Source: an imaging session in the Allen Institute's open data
# A motor cortex neuron that started stronger after a win but did not learn

For twenty minutes, one neuron in a mouse's motor cortex controlled the animal's access to water. In this kind of experiment the chosen neuron usually becomes more active within minutes. This one lost about two thirds of its activity, and ended far quieter than it had been while the mouse sat with nothing to earn.

Yet successive trials were linked. After a rewarded trial, the neuron often burst as the next trial opened; after a failure it seldom did. Another cell often stayed active for tens of seconds after water. So an active state outlasted success by a trial or two, and nothing accumulated. Two circumstances may have mattered: a pulse of blue light followed every trial, and much of the feedback the mouse received was measurement noise.

## The circuit and the task

Layer 2/3 of primary motor cortex is a recurrent network of excitatory pyramidal cells and inhibitory interneurons. It combines sensory, frontal and thalamic input and drives the deeper layers that command movement. A brain-computer interface lets the experimenter decide which of its cells matters. Across 78 sessions in ten mice, Daie and colleagues (bioRxiv preprint, 2026) found that such a "conditioned neuron" increased its activity 2.2-fold within 40 trials, more than its neighbours did, and that success rates rose with it.

Here, 21 hand-picked cells were followed about 19 times a second, 125 µm deep, near the top of layer 2/3. The mouse was a seven-month-old female whose excitatory neurons made the calcium indicator jGCaMP8s. Her previous training is not recorded. Activity is given as ΔF/F, the fractional rise in fluorescence over baseline. A "burst" means a smoothed rise above 0.5.

After a rest recording of about two and a half minutes came 83 trials. Each began with a water spout withdrawing and a tone sounding. Fluorescence above a fixed threshold in the conditioned neuron made the spout step closer, and the brighter the cell, the faster the steps. If the spout made eleven steps, or 6 mm, within ten seconds, a lick released a drop. Then, whatever the outcome, blue light came on for about 2.5 seconds. The cells could not be seen during the light or for just over a second afterwards.

All measurements below come from this one session in one mouse.

## The conditioned neuron faded

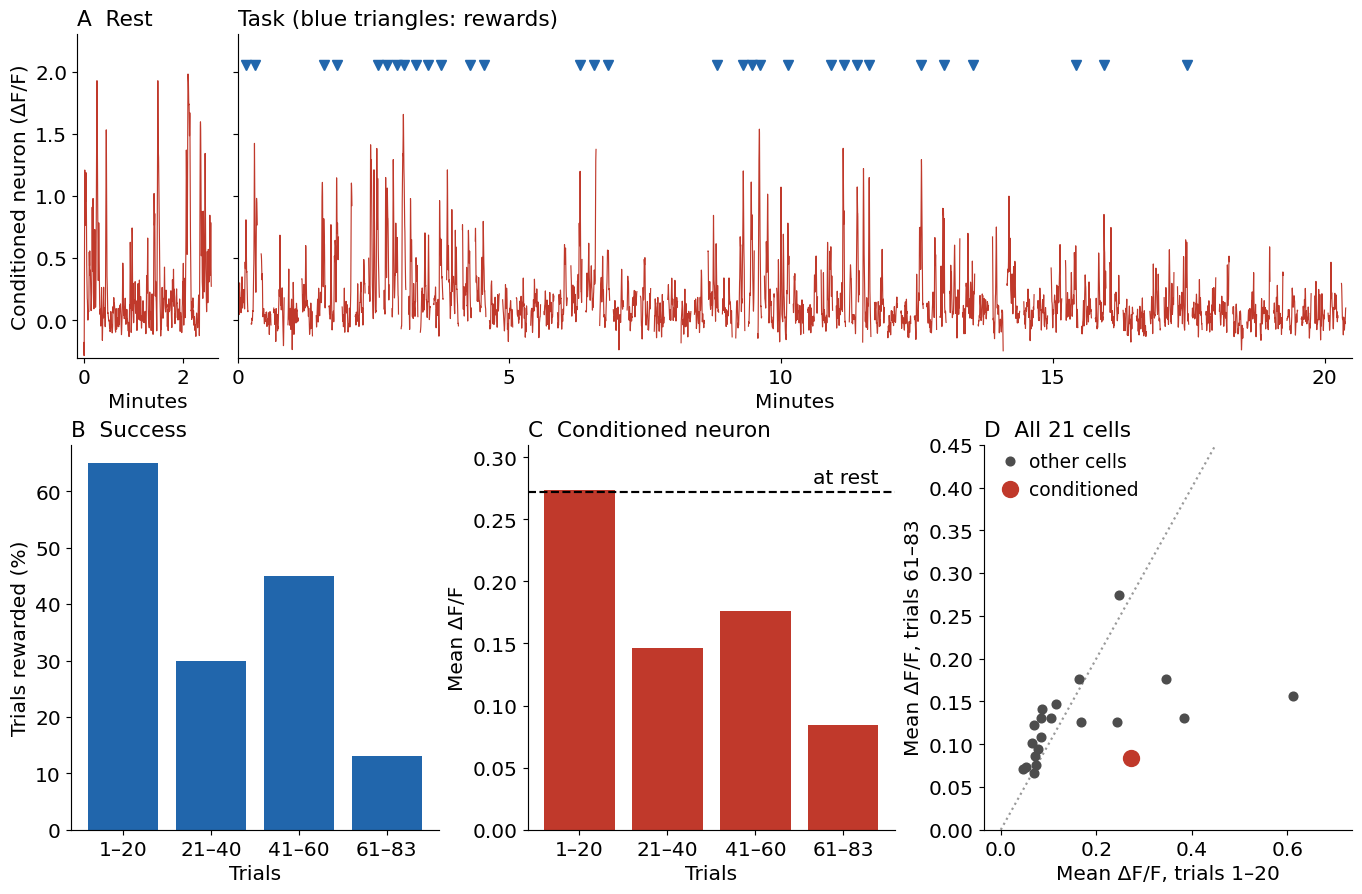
The mouse earned 31 rewards. She succeeded on 13 of the first 20 trials, 6 of the next 20, 9 of the next 20, and only 3 of the last 23 (panel B). The conditioned neuron's mean activity fell from 0.27 in the first block to 0.08 in the last (panel C). Its bursts dropped from 9.2 to 2.6 a minute and became smaller.

There was a promising spell. Nine of trials 11 to 20 were rewarded, four of them in under four seconds, and the neuron averaged 0.36. But it had already averaged 0.27 at rest, against 0.16 over the whole task. Its resting activity, played through an approximation of the reward rule, would have won roughly half to three quarters of trials, depending on how a small difference in brightness is treated. The mouse actually won 37%. The short rest recording makes this estimate rough, but the neuron clearly made no lasting gain.

Four other cells lost between about half and three quarters of their activity, while 15 of the remaining 16 held steady or rose slightly (panel D). The fading group included the conditioned neuron's three most correlated partners, though not a fourth that was almost as closely tied to it. The fading cells were also among the most active at the outset, and so had the most to lose.

A dimming image is an unlikely cause. The neuron's baseline brightness fell only 5%, its activity was barely related to estimated focal depth, and it still halved when measured against each block's own baseline. The mouse still wanted water: she collected every drop, typically 0.13 seconds after the spout arrived, and did not slow down. But she gave up licking sooner, about six seconds after a reward in the first block and two in the last. Judged by brain movement she was stillest in the last block, yet she moved no less in the second than in the first, while the neuron's activity nearly halved. Waning engagement may have withdrawn drive from this group of cells, but stillness alone does not explain the fade.

## Trials opened more strongly after a win

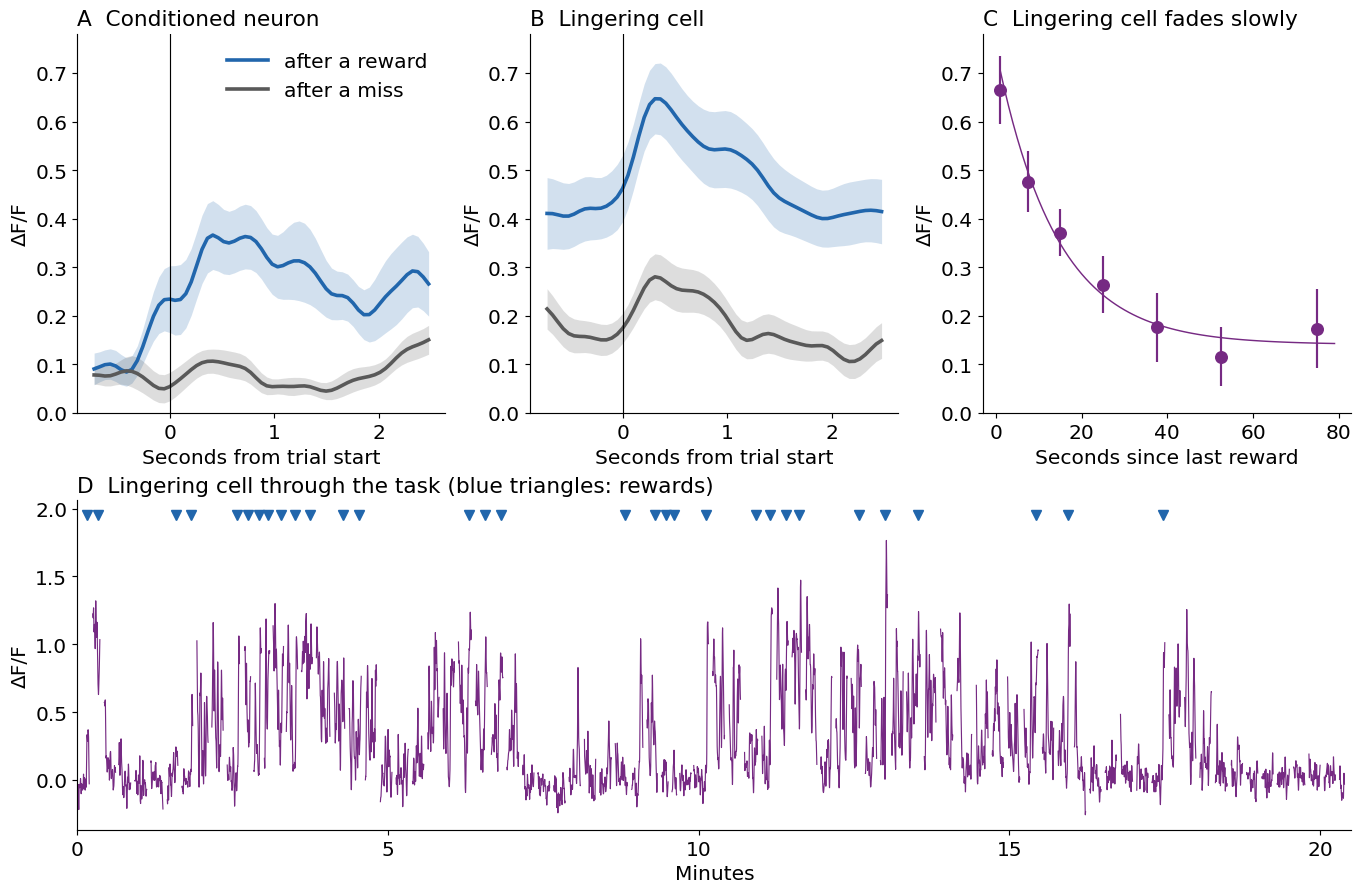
The conditioned neuron burst within the first two seconds on 12 of 31 trials that followed a reward, and on just 3 of 51 that followed a miss. Over the first 1.5 seconds it averaged 0.32 after a reward and 0.08 after a miss (panel A; shading shows standard errors). Sliding the sequence of outcomes against the activity never produced so large a difference in any of the 81 possible shifts.

This was fresh activity. About seven seconds and a light pulse separated a reward from the next trial, and a trial could not start until the neuron had fallen quiet. That check ended 0.8 seconds before the start, and four of the 12 bursts were under way before the spout withdrew or the tone sounded. The difference survived leaving out the best run of trials (0.24 against 0.07), leaving out starts with licking (0.24 against 0.08), and allowing for the slow decline. The outcome two trials back added nothing measurable.

It need not be a memory of the water, however. Rewards were earned by large bursts, and a larger burst predicted a stronger start to the next trial even among rewarded trials alone (rank correlation 0.45). Allowing for the neuron's own activity on the previous trial shrank the effect of reward from 0.22 to between 0.07 and 0.11, which is borderline at best. One spell of high activity may produce both the win and the strong start that follows.

Early bursts paid, as the task dictates. Twelve of the 15 trials that had one were won, against 19 of the other 68. Successes tended to come in runs: 52% of trials were won after a reward and 27% after a miss, although this could be chance once the decline is taken into account.

A likely mechanism is a state of arousal or movement that spans trials and that reward may prolong. In keeping with this, the brain was about 0.3 µm more displaced at starts that followed a reward. The later bursts could also be sensory, because the spout withdraws from closer to the face after a success. Either way, a run of wins can look like rapid learning while resting on a passing state.

## One cell lingered for tens of seconds

The most unusual cell did little during the approach to reward. It rose clearly on 18 of the 31 rewards, about half a second after the water arrived, and on average was still near its peak, around 0.8, two seconds after the water. Just before the next trial it stood at 0.41, compared with 0.17 after a miss (panel B above). Most of this difference remained after allowing for the cell's own earlier activity. The start of the trial then added a brief response on top of either level.

On average, this "lingering cell" relaxed after a reward with a time constant of about 14 seconds, with a plausible range of 7 to 38 (panel C). Its individual calcium peaks typically halved in 0.9 seconds, so the slow tail very probably reflects continued firing. The effect of reward reached further back than in the conditioned neuron. A reward one trial back added 0.24 to its activity at the start of a trial, a reward two trials back added 0.23, and one three back added only 0.06.

The smooth average hides something more like a switch (panel D). The cell stayed active for as long as ten consecutive trials and silent for as long as nine, about two minutes each. From the silent state, it turned on after 7 of 12 rewards and 5 of 32 misses. It was an unreliable record: it ignored one quick run of rewards midway through, and sometimes turned on before a winning run began. Taking only the first reward of each run, its rise from that trial to the next was not statistically reliable.

The conditioned neuron's closest partner, meaning the cell most correlated with it, was also raised between trials after a reward (0.35 against 0.09). Such activity could come from recurrent excitation or from slow neuromodulatory input. It could equally follow a posture or mouth movement that outlasts drinking. That these cells supply the conditioned neuron's strong starts is a guess.

## The spout moved even when the neuron was quiet

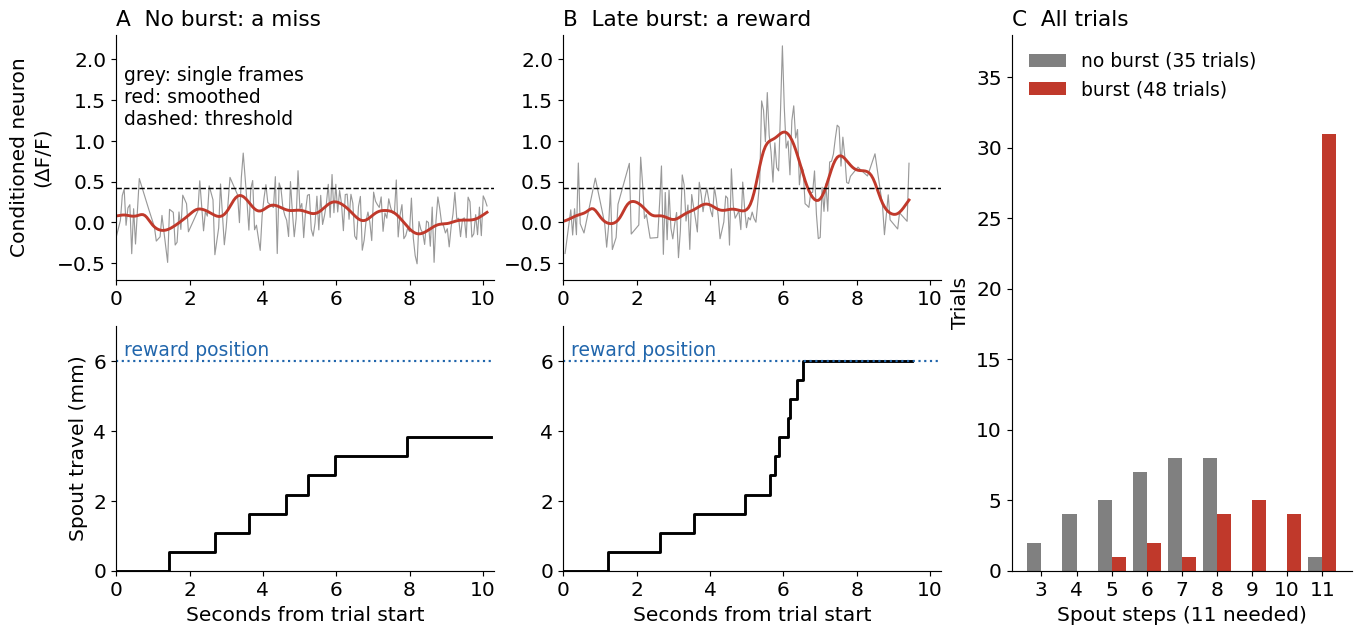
The reward threshold sat only 1.6 standard deviations of frame-to-frame noise above the conditioned neuron's baseline. While the cell was quiet, about 5% of frames crossed it anyway. These crossings lasted a single frame and lacked the decaying tail of a calcium signal, but they added up to move the spout.

On the 35 trials without a burst, the spout still travelled a median of 6 of the 11 steps (panels A and C). Of all 702 steps, 43% came when the neuron's smoothed activity had stayed below 0.25 for the preceding half second. Reward itself remained tied to real activity. None of the 35 burst-free trials was won, though one made its last step just as time ran out, whereas 31 of the other 48 were. In a trial like the one in panel B, noise brought the spout part of the way and a burst finished the job.

These accidental steps offer a natural test of whether the cells respond to the moving spout. Across 219 of them, none of the 20 neighbours responded detectably, and their average change was within 0.01 of zero. The conditioned neuron did begin bursting more often when the spout was close: 9.2 times a minute after six or more steps, against 3.4 after two or fewer. However, weak activity both advances the spout and may herald a burst, and allowing for that left the effect inconclusive.

The mouse therefore faced a hard problem of assigning credit. The spout approached on every trial, whether or not her brain had done the right thing, and only its speed and final arrival told the two apart. A low threshold is not itself unusual: Daie and colleagues set theirs at the cell's resting median, lower than here, and their mice learned. But in their sessions most of the spout's travel came in the last second before reward, and here only about a third did. That may have weakened learning, though the session cannot prove it.

## The neuron fired with a group that existed before the task

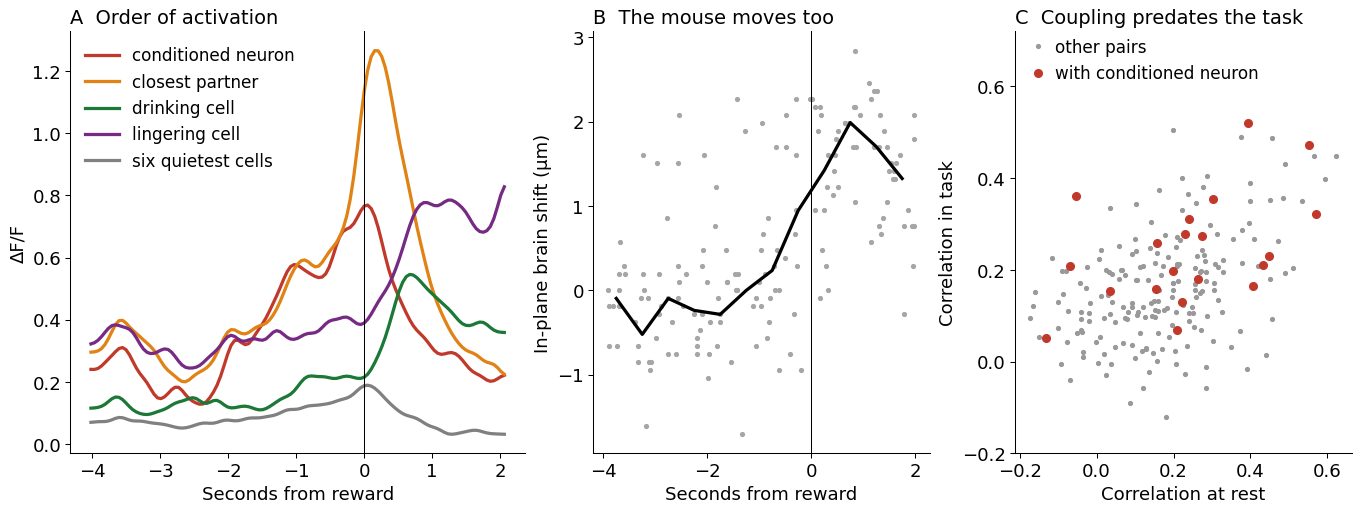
Rewards arrived on a wave of activity. Seventeen of the 21 cells were more active around reward than at randomly shifted times. Many of these rises were small, about 0.1, and may be light from surrounding axons and dendrites: only nine survived subtracting the signal of the six quietest cells, a stand-in for that background. Four cells rose by 0.4 to 0.7.

The wave had an order (panel A). The conditioned neuron reached half of its rise about 1.3 seconds before reward, as the task more or less guarantees. Its closest partner reached that point 0.3 seconds before reward and peaked higher, at 1.3, just after the water came. A "drinking cell" followed 0.3 seconds after reward, and the lingering cell at 0.5 seconds. Other partners rose too close in time to the conditioned neuron to be ranked against it.

This coupling largely predated the task. The average correlation between cells was 0.18 at rest and 0.17 during the task, and the same pairs tended to be strongly coupled in both (r = 0.45 across 210 pairs; panel C), even with background removed. The neighbours predicted 39% of the conditioned neuron's variance in held-out stretches of the task. A prediction built only from rest still tracked the neuron during the task, with a correlation of 0.60, although a plain average of the neighbours did as well. One cell, seldom active at rest, went from no correlation with the conditioned neuron there (−0.05) to 0.36 in the task.

The body took part. The brain began to shift in the second before reward and was displaced by about 2 µm during drinking (panel B). Image movement and background light explain only some of the shared activity. Movement accounted for about 13% of the conditioned neuron's variance, or 23% if allowed to register half a second later, and background for 10%. The strongest partnerships remained above 0.4 with that background removed. Partners also joined in 35 bursts that occurred more than two seconds from any recorded lick, although licks that missed the spout went unrecorded.

Most probably, the conditioned neuron belongs to a group that shares input related to some movement or effort, and the mouse won by recruiting the group. That would also explain why several members faded together. The cells' positions were not available, so it is unknown whether the partners were also near one another.

## Cells passed through busy and quiet spells lasting minutes

Although the pattern of coupling persisted, individual cells changed their levels sharply. One was the busiest of all at rest, spending 40% of its time above the burst level, and then spent only 4% of the task there. Yet it was already silent in a 45-second recording made shortly before the first trial, when the light was apparently being tested.

Three cells did the reverse, rising from means of 0.07 or 0.08 at rest to between 0.17 and 0.28 in the task. They included the two cells that followed water, the drinking cell and the lingering cell, whose time above the burst level went from under 1% to 25%.

Such swings were not special to entering the task. These four cells had resting levels outside their range across equally long stretches of the task. But any one of those stretches, compared with the others, typically had five cells out of range. Slowly changing input that accompanies licking, posture and alertness probably shifts which cells are busy from minute to minute. One short rest recording cannot separate that from an effect of the task or the light.

## The blue light left no clear shift in activity

The light filled 17% of the task period. On missed trials, where drinking does not confuse the comparison, mean activity 1.4 to 2 seconds after the light differed from activity just before it by −0.02, with a standard error of 0.015. No single cell changed reliably, and the conditioned neuron's change was essentially zero. There was no sign of a lasting rebound or of strong suppression, although a brief one would have been missed.

Cells preserved their moment-to-moment levels only slightly less well across the light than across equal intervals within a trial (median correlation 0.17 against 0.22). The end of a trial could do that by itself. The lingering cell was unaffected (0.53 against 0.46), so its state outlasted both events.

The records do not say where the light was aimed or what it was meant to act on. They list an injection without naming its contents. The light could have driven an opsin, but the schedule resembles those used with paAIP2, a light-activated inhibitor of the plasticity enzyme CaMKII. Widmer, O'Toole and Keller (eLife, 2022) drove that inhibitor in visual cortex with blue light on for 20% of the time. Hattori and colleagues (Nature Neuroscience, 2023) lit orbitofrontal cortex for three seconds after every trial, and found that CaMKII-dependent plasticity was needed for slow improvement across sessions but not for adjustment from trial to trial.

A circuit with blocked plasticity might look like this one, with brief carry-over between trials and no lasting gain. That is only a guess. Every trial had light, so there is no internal control, and noisy feedback or waning effort could each produce the same failure. What the session does show is that raised activity in these layer 2/3 cells can carry from a successful trial into the next without the rewarded neuron becoming any easier to recruit over time.

